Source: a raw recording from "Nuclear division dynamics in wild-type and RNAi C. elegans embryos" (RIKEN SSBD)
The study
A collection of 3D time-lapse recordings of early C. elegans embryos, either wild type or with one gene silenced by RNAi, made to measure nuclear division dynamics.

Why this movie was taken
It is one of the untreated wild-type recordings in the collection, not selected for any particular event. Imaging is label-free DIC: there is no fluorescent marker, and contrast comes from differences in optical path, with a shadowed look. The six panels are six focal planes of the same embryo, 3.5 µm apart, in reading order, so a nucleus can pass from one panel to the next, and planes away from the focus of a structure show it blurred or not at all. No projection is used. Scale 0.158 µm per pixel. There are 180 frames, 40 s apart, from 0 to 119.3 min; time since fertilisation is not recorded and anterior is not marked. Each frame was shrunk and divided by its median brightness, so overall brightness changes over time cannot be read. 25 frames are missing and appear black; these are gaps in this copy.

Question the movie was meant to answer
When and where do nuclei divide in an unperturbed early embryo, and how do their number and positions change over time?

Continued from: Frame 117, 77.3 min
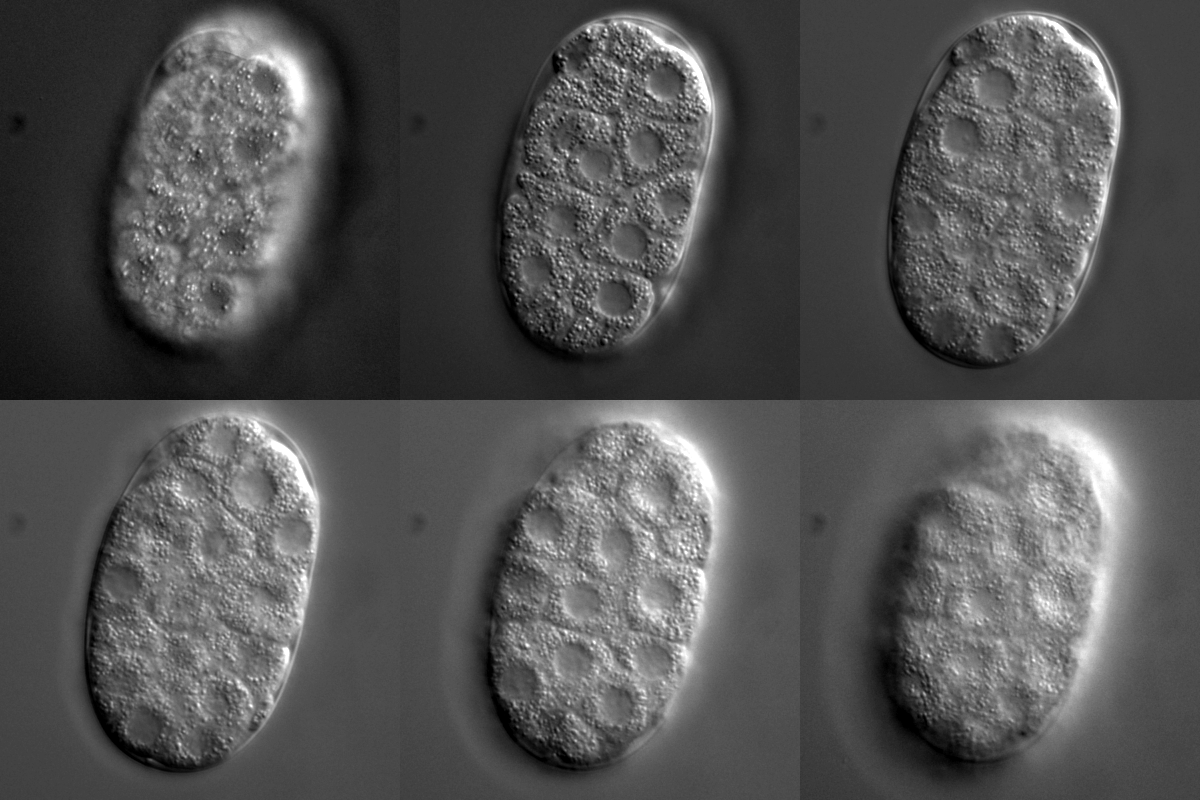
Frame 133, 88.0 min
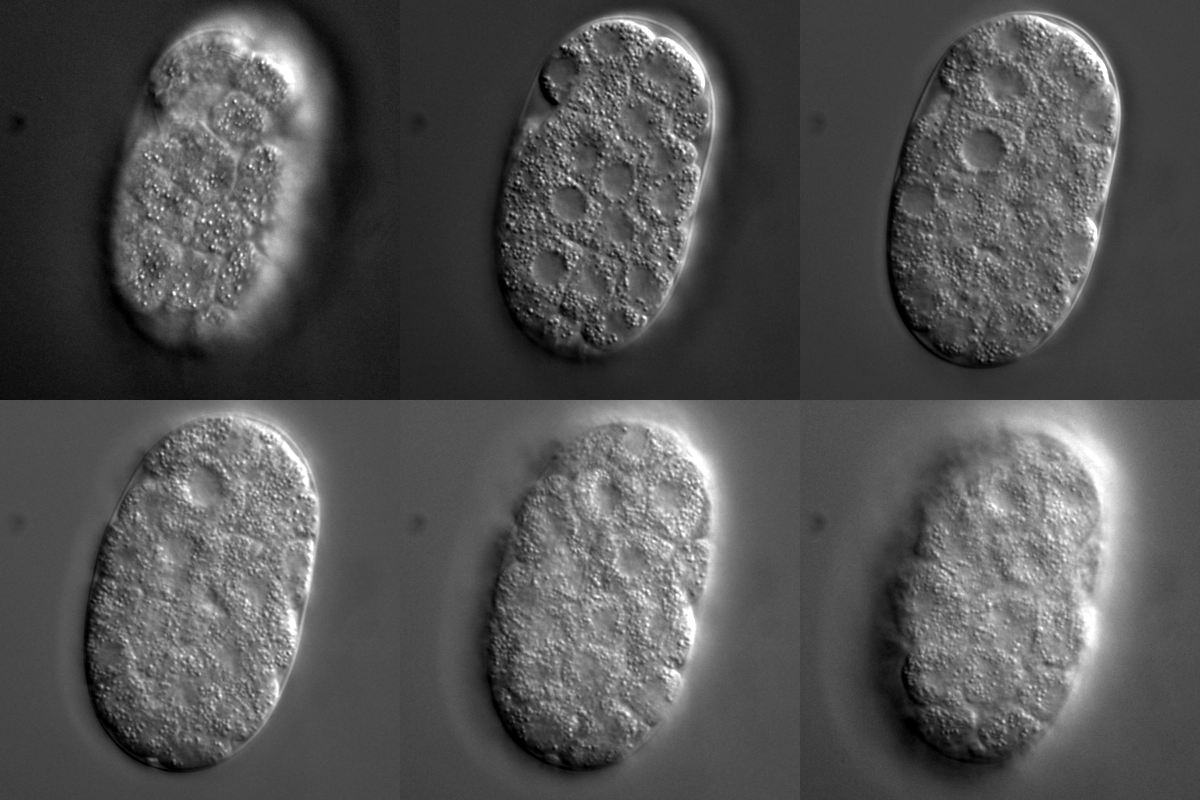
The 16 AB cells have entered their next mitosis, probably after C's daughters divided. In the deep posterior-dorsal region, one nucleus is blurred and another clearing is elongated at 80.6 min. New boundaries follow by 82.6 min, then small nuclei by 84.6-86.0 min, which enlarge by 88.0 min. If both C daughters divided, the embryo reached about 28 cells before AB cleaved.

AB nuclei on the shallow anterior side begin losing their outlines around 86.0 min, and most deep ones follow by 88.0 min. Sharp clefts separate rounded cells on both flanks and at the anterior tip, so some AB cells may already be cleaving. This cycle lasted about 25 min, well beyond the previous 17 min.

Round nuclei persist ventrally, probably in MS and E descendants. One probable E nucleus shifts a few micrometres inward while a gap opens near the ventral-posterior surface. This would suit E ingression, whose cells elsewhere delay division, but crowding by rounded neighbours is an alternative. A small posterior-ventral cell, perhaps P4 or D, also rounds out.

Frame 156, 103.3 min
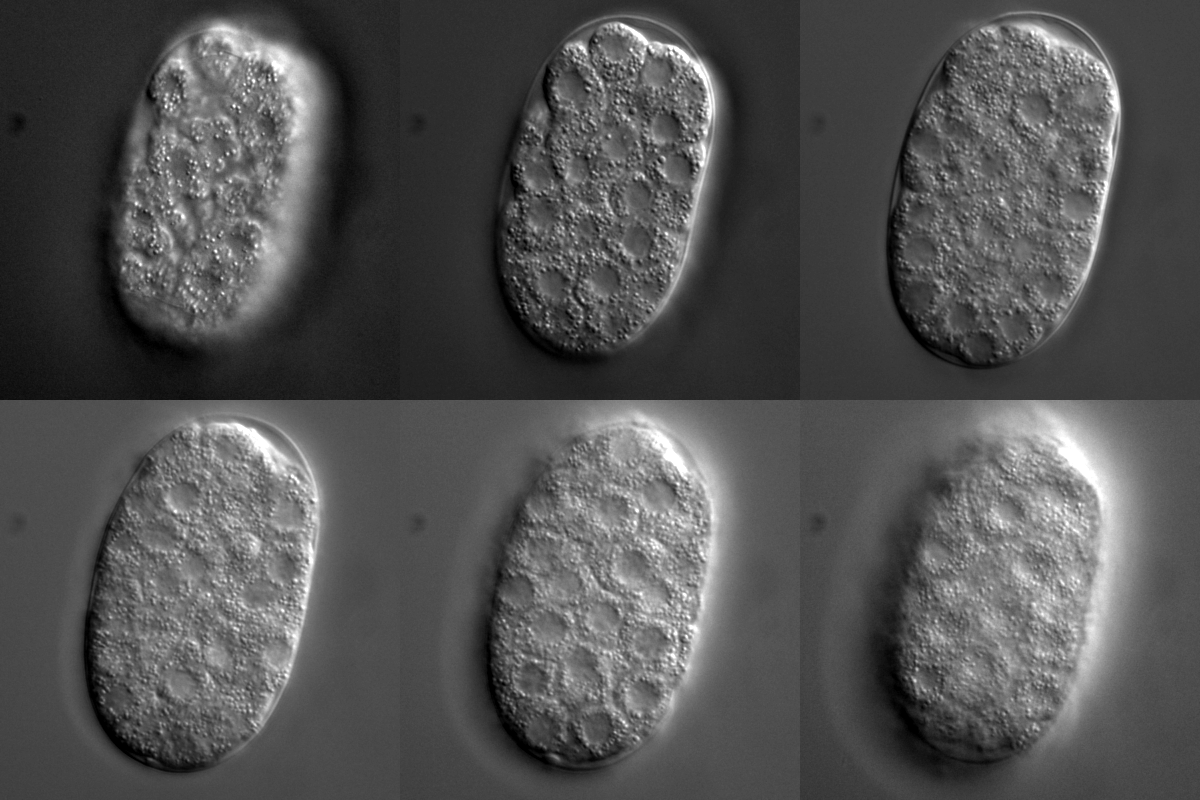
The 16 AB cells complete their division to about 32, and the ventral lineages then follow, so the total is probably in the mid-forties or near fifty. Small AB nuclei show on both flanks by 93.3–96.0 min and are smooth and round in most planes at 103.3 min, so most AB cells are back in interphase. Each round halves cell volume without growth, leaving smaller, more crowded nuclei.

The two large posterior nuclei in the middle planes, probably Ea and Ep, are crisp at 90.6 min but lose that appearance one after the other between 92.0 and 94.0 min. This suggests delayed E mitosis, with the cells already inside; I cannot trace their furrows. Ventral cells, probably MS descendants, keep large nuclei until about 93.3 min. Elongated clearings and sharply rounded shallow cells appear from 96.0 to 100.6 min, then smaller cells and nuclei, suggesting another MS division.

The narrow gap already present between the posterior-dorsal tissue and the shell looks wider from about 98.0 min, while the cells beside it bulge outward. Cortical rounding or internal rearrangement could cause this; DIC cannot separate them.

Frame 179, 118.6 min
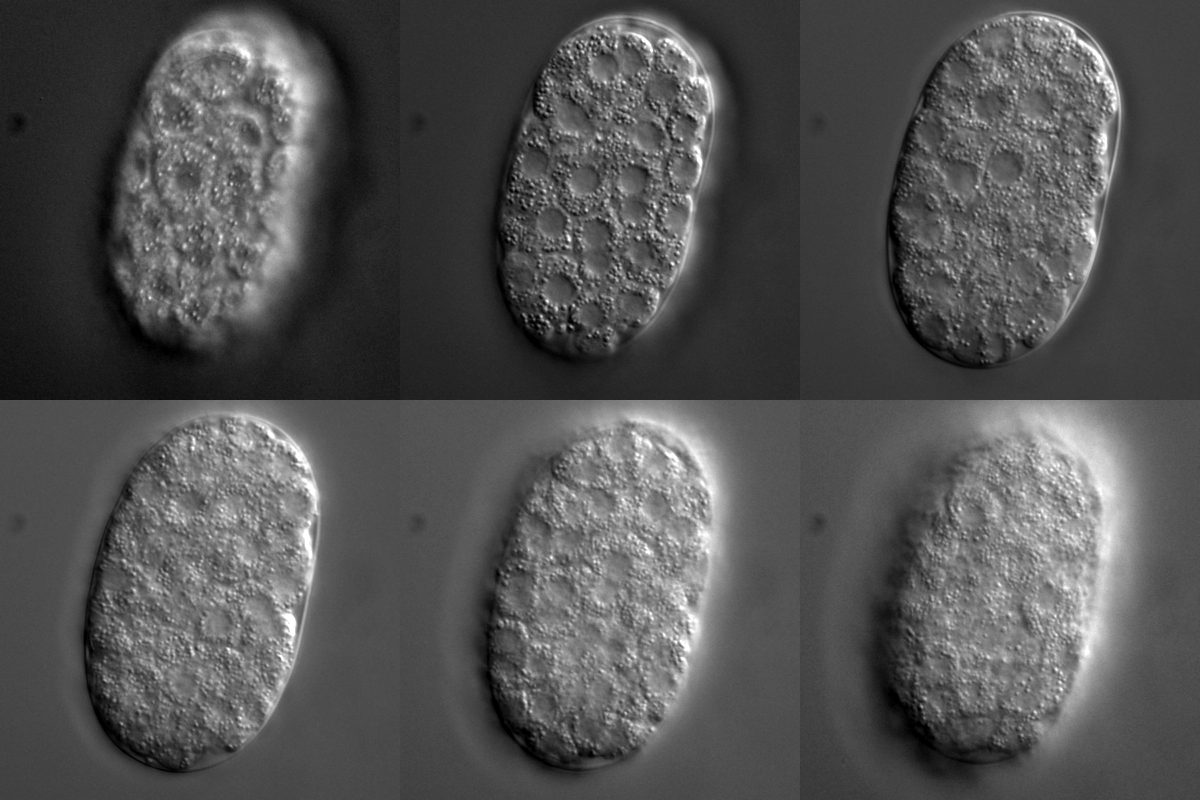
Most AB cells appear to leave interphase and enter another division, about 26–27 min after their last nuclear breakdown. Nuclei stay round and smooth in most planes through 108.6 min, and granule-free area is greatest near 111 min, then falls until about 115–117 min. By 113.3 min nuclei at the anterior end and in much of the deep half have lost their outlines, and elongated clearings and new boundaries follow by 116.0 min. This fits envelope breakdown, spindle assembly and the start of cytokinesis. Small compartments at the anterior tip and a scalloped dorsal flank at 116.0–118.6 min suggest new cells, but completion is not established. Full division would give 64 AB cells.

Crisp nuclei remain in the shallow and middle planes at 118.6 min, so division is not embryo-wide; probable MS or E descendants may account for the ventral ones.

The posterior-dorsal gap persists at 110.6 min, with clefts between neighbouring cells, and a dorsal notch opens near mid-length at 113.3 min. Both largely close by 118.6 min. Rounding and repacking of dividing cells, possibly including C descendants, could explain this, making lasting tissue retraction less likely.

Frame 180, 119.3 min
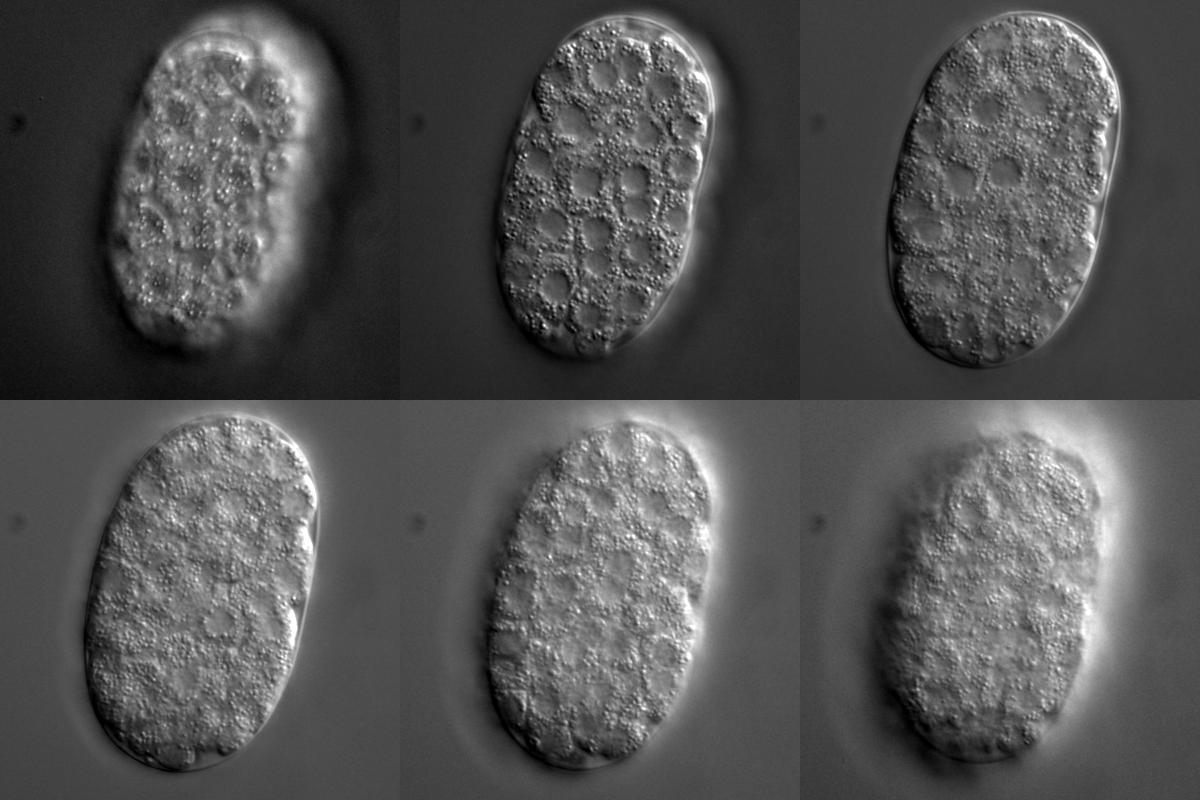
The embryo is probably finishing a round of division rather than starting one, at least on its shallow side. In the second plane, near mid-length, a clearing that has been drawn out along the embryo for about 5 min shows two small, smooth, round areas lying end to end by 119.3 min, the second having sharpened over the last minute. These may be sister nuclei whose envelopes have re-formed and are beginning to swell, though DIC shows no chromosomes, the two areas were already partly distinct before, and neighbouring unrelated nuclei could look similar. A second clearing, more posterior in the same plane, lengthens instead of separating, so not every shallow cell has finished. Some of the crisp shallow nuclei I read at 118.6 min as undivided may therefore be newly formed daughters.

Elsewhere little changes: deep nuclei remain indistinct, and the dorsal flank stays scalloped, so completion of this AB round to 64 cells is not shown. The recording ends with divisions staggered by lineage. AB nuclear breakdowns were spaced roughly 13, 16, 17, 25 and 27 min apart, so its cycles lengthened as the cells became smaller.

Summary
The early embryo divides a fixed volume without growth. Granule-free nuclei enlarge in interphase and give way to spindles, then furrows partition the cytoplasm. The zygote lost its nuclear outline by 0.7 min and cleaved by 5.3 min into larger AB and smaller P1, as expected from PAR-biased cortical pulling. AB had divided by about 18.7 min and P1 by 20.0 min, giving four cells whose contacts permit known Notch and Wnt signalling. AB daughters divided near 30–31 min, EMS by 36.0 min and P2 by about 40–44 min. AB descendants then divided in near-synchronous waves around 46, 63, 89 and 115 min, the last unfinished. MS and E followed separately near 53–54 min, C probably near 58 min, P3 probably near 65–67 min, MS daughters probably near 73–75 min and C daughters probably near 82 min. Cells rounded and clefts opened during mitosis, then contacts broadened as they repacked. Probable late E and MS divisions after 92 min left a dense, lineage-staggered embryo at 119.3 min.

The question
Partly. The movie clearly times early divisions: 0.7–5.3 min (zygote), 14.0–20.0 min (AB, P1), 28.0–31.3 min (AB daughters) and 32.0–39.3 min (EMS, start of P2 cytokinesis). Nuclei re-form beside new boundaries, then usually move toward mid-cell; later they crowd both flanks and the interior. Numbers rise from one cell to four at 20.7 min, probably seven at 36.7, twelve at 50.7, fifteen at 62.0, about 26 by 77.3 and the mid-forties or more by 103.3. After about 62 min, pairing and totals become inferences because nuclei overlap between planes, chromosomes are unresolved and frames are missing. Completion of 64 AB cells is not shown.

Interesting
1. AB nuclear breakdowns were about 13, 16, 17, 25 and 27 min apart. In other embryos AB cycles lengthen smoothly, as a power of about 0.27 of cell volume, through a longer intermitotic phase [PMC4309120]; that predicts about a fifth more per halving, whereas here one step, from 17 to 25 min, is nearly half. Falls in granule-free area suggest a similar jump in two other wild-type recordings of this set (about 19 to 26 and 16 to 24 min), though that measure mixes lineages. I am confident of slowing, and moderately of the step. Histone and PCNA reporters, altered embryo size and *atl-1* or *chk-1* RNAi would test whether volume, checkpoint activity or S phase sets it.

2. Nuclei born beside the new boundary reached mid-cell within a few minutes, clearly in AB (5.3–8.7 min) and EMS (20.7–24.7 min), while P2's nucleus passed mid-cell and settled toward the posterior cortex. Dynein pulling on astral microtubules is likely, though shape relaxation could help. The movement is well supported; its cause is not. Tracking centrosomes, then inactivating temperature-sensitive dynein after furrowing, would separate these.

3. EMS spread along ABa while P2's nucleus shifted dorsally by 28.0 min, as ABa and ABp entered mitosis; P2's nucleus moved back ventrally by 31.3 min. Mitotic cells may squeeze softer neighbours inside the shell. This is a moderate-confidence guess. Membrane and myosin imaging, shell removal and delayed AB mitosis would test it.

